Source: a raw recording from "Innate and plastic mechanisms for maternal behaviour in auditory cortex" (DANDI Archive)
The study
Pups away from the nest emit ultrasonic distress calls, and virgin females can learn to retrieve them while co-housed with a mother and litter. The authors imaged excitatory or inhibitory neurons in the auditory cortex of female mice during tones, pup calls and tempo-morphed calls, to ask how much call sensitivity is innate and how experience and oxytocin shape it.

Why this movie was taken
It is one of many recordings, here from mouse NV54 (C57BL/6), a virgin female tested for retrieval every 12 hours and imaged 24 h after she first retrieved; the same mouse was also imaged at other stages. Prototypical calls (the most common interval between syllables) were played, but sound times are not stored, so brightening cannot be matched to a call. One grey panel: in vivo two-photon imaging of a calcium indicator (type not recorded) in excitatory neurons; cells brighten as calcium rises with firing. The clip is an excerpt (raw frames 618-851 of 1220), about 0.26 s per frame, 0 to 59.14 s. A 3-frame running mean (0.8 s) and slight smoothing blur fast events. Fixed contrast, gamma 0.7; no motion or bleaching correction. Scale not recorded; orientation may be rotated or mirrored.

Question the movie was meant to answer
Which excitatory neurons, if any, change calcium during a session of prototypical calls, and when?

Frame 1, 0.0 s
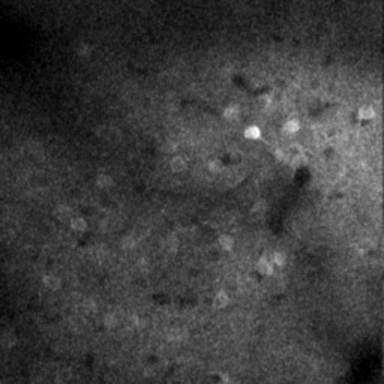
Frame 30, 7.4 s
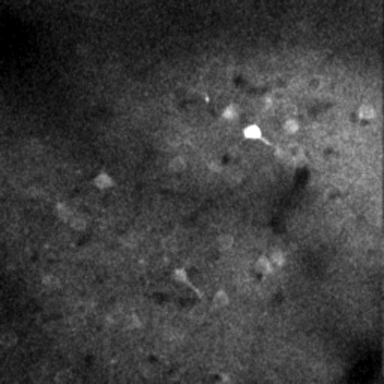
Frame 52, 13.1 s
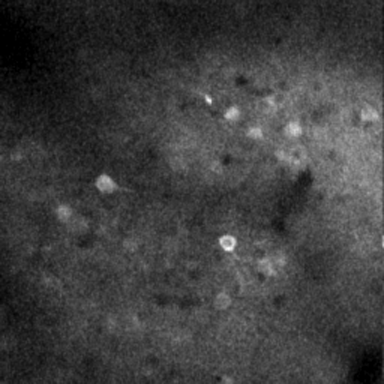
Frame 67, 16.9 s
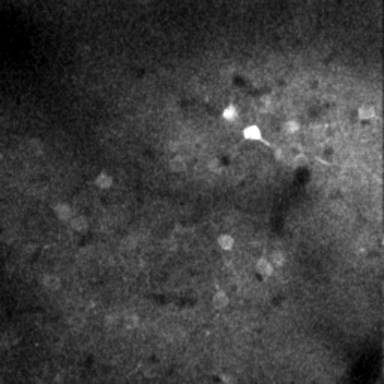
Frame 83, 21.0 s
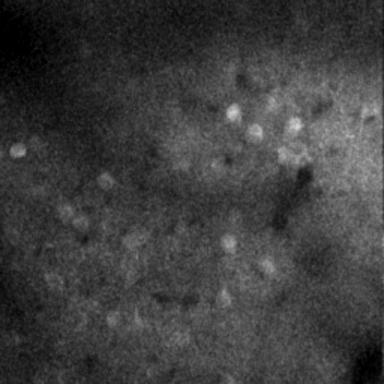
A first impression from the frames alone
One excitatory neuron bursts every ten seconds or so for the whole minute. Seen: the soma surges at about 6, 16.3, 26.6, 36.5, 47 and 57.3 s, with intervals of 9.9-10.6 s. It is already bright and falling at 0 s, as an earlier burst about ten seconds before the 6 s one would leave it. Its bright neighbours do not surge with it, and the rises near 47 and 57 s come in nearly still tissue, so focus does not explain the series. Inference: the pacing could be a regularly repeated call, a slow arousal or respiratory-vascular rhythm, or a rhythm within the cell or its network. Five other recordings checked earlier showed no comparable pattern in their brightest cells, which makes this cell unusual. Six events in one excerpt cannot identify the cause.

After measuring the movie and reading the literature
A neuron probably answering every pup call
One brain cell in a mouse's hearing cortex lit up six times in a minute, every 10.3 seconds, on a beat that faint whole-tissue brightening also follows in other pup-call recordings, so it is most likely answering each played call, although the sound times were never stored.

What is missing comes first: sound times are not stored, no silent session was available and the Methods could not be opened. That the cell answers a sound is therefore inferred.

What is seen is solid. One excitatory neuron in auditory cortex of mouse NV54 bursts six times in a minute at 9.9-10.5 s intervals, mean 10.3 s, or 40.2 frames. Its calcium roughly doubles or more, a lower bound because most peaks are clipped. Its rate of rise does not follow image shift (r=0.01), though brightness itself correlates weakly (r=0.32), and two of six onsets carry shifts of 1.2 and 2.3 pixels. The three-frame average can blur onsets by about a frame but cannot make a ten-second beat.

The first reader called the cell alone and unmatched. Both need narrowing. A second cell shares four beats clearly and one weakly, and misses one; still, 19 of 22 cells with several events ignore the beat. The same site in the naive session bursts on six of six beats, and in the six-day session on three of six.

Counted from the start of each raw recording, the bursts fall near the start of a 40-frame cycle in all three sessions of this mouse. The excerpts begin at unrelated points of that cycle, so the cutting did not create this. Whole-field brightening repeats it: among 26 periods tested, 40 frames ranks first even without the main movie (four call movies, p=0.002). This suggests an outside event tied to the recording clock.

Several results go the other way. Cell onsets without the main movie reach only p=0.07, and 40 ranks fifth. Held out one at a time, no movie passes on cells and one of five passes on field brightness; the naive session fails on the field (p=0.69). Cells other than this one in the main movie show no pooled locking (p=0.58). An earlier p of 0.005 used a window chosen after looking. Evidence from the other mouse, NV32, is one cell with three onsets plus weak field brightening.

Recording lengths of 30x40+20 and 50x40+20 frames, with three calls named in the file, suggest ten plays per call, but the tone movie does not fit that rule. I put a sound-evoked response at about 85%; a trial-locked click, light or movement is the main alternative.

Reliable, sparse sound responders are already known: PMC7459331 shows them for trained sounds. Nothing new in kind remains. The practical lead is that lost call times may be recoverable from frame number. Whether one cell stays responsive from the naive stage to six days is open, because the naive focal plane differs.

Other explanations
Trial-locked but non-acoustic cause (click, light, equipment), or movement or arousal set off by each call: about 8%; no running or pupil record, cannot be tested. Intrinsic or local network rhythm near 10 s: about 4%; would need to match the recording clock by chance in three sessions of this mouse; a second cell shares the beat. Slow vascular, respiratory or arousal rhythm: about 2%; 19 of 22 multi-event cells do not follow, though whole-field brightness weakly does, which also fits neuropil answering a sound. Focus, motion or laser power: under 1%; field changes are -0.9 to +6.2% while the soma about doubles, though two onsets carry 1.2 and 2.3 px shifts. Chance: under 1% for the main cell's regularity.

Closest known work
Nearest opened: PMC7459331 (passages): sparse auditory cortex cells burst reliably to a trained sound, one on nine consecutive trials, while most neighbours respond weakly. Same: sparse, large, trial-reliable. Differs: trained noise and chords, random 5-10 s spacing, known sound times, spikes recorded. PMC8387235 (opened), same laboratory: played-back pup-call responses in virgin auditory cortex grow during co-housing; photometry and single units. PMC13431271 (opened): no significant population photometry response to calls alone. PMC13321355 (opened): cites the source; no comparable trace. PMC5830453 (not opened; opening text): tagged cells responding to natural sounds. Left as new: nothing in kind; only that the missing call times may be recoverable from frame number.

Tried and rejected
Population period scan in main: nothing near 10 s. Gap-shuffle p values for cells with one or two events are degenerate and ignored. First registration script failed, redone in a check. Cell (180,28) in 0860 looked locked but was not (onset phases 3.0, 6.1, 34.7, 20.5). Held-out phase test and period scan on cell onsets: weak. The 40n+20 length rule fails for the tone movie. Searches for a 0.1 Hz single-cell rhythm found no match.

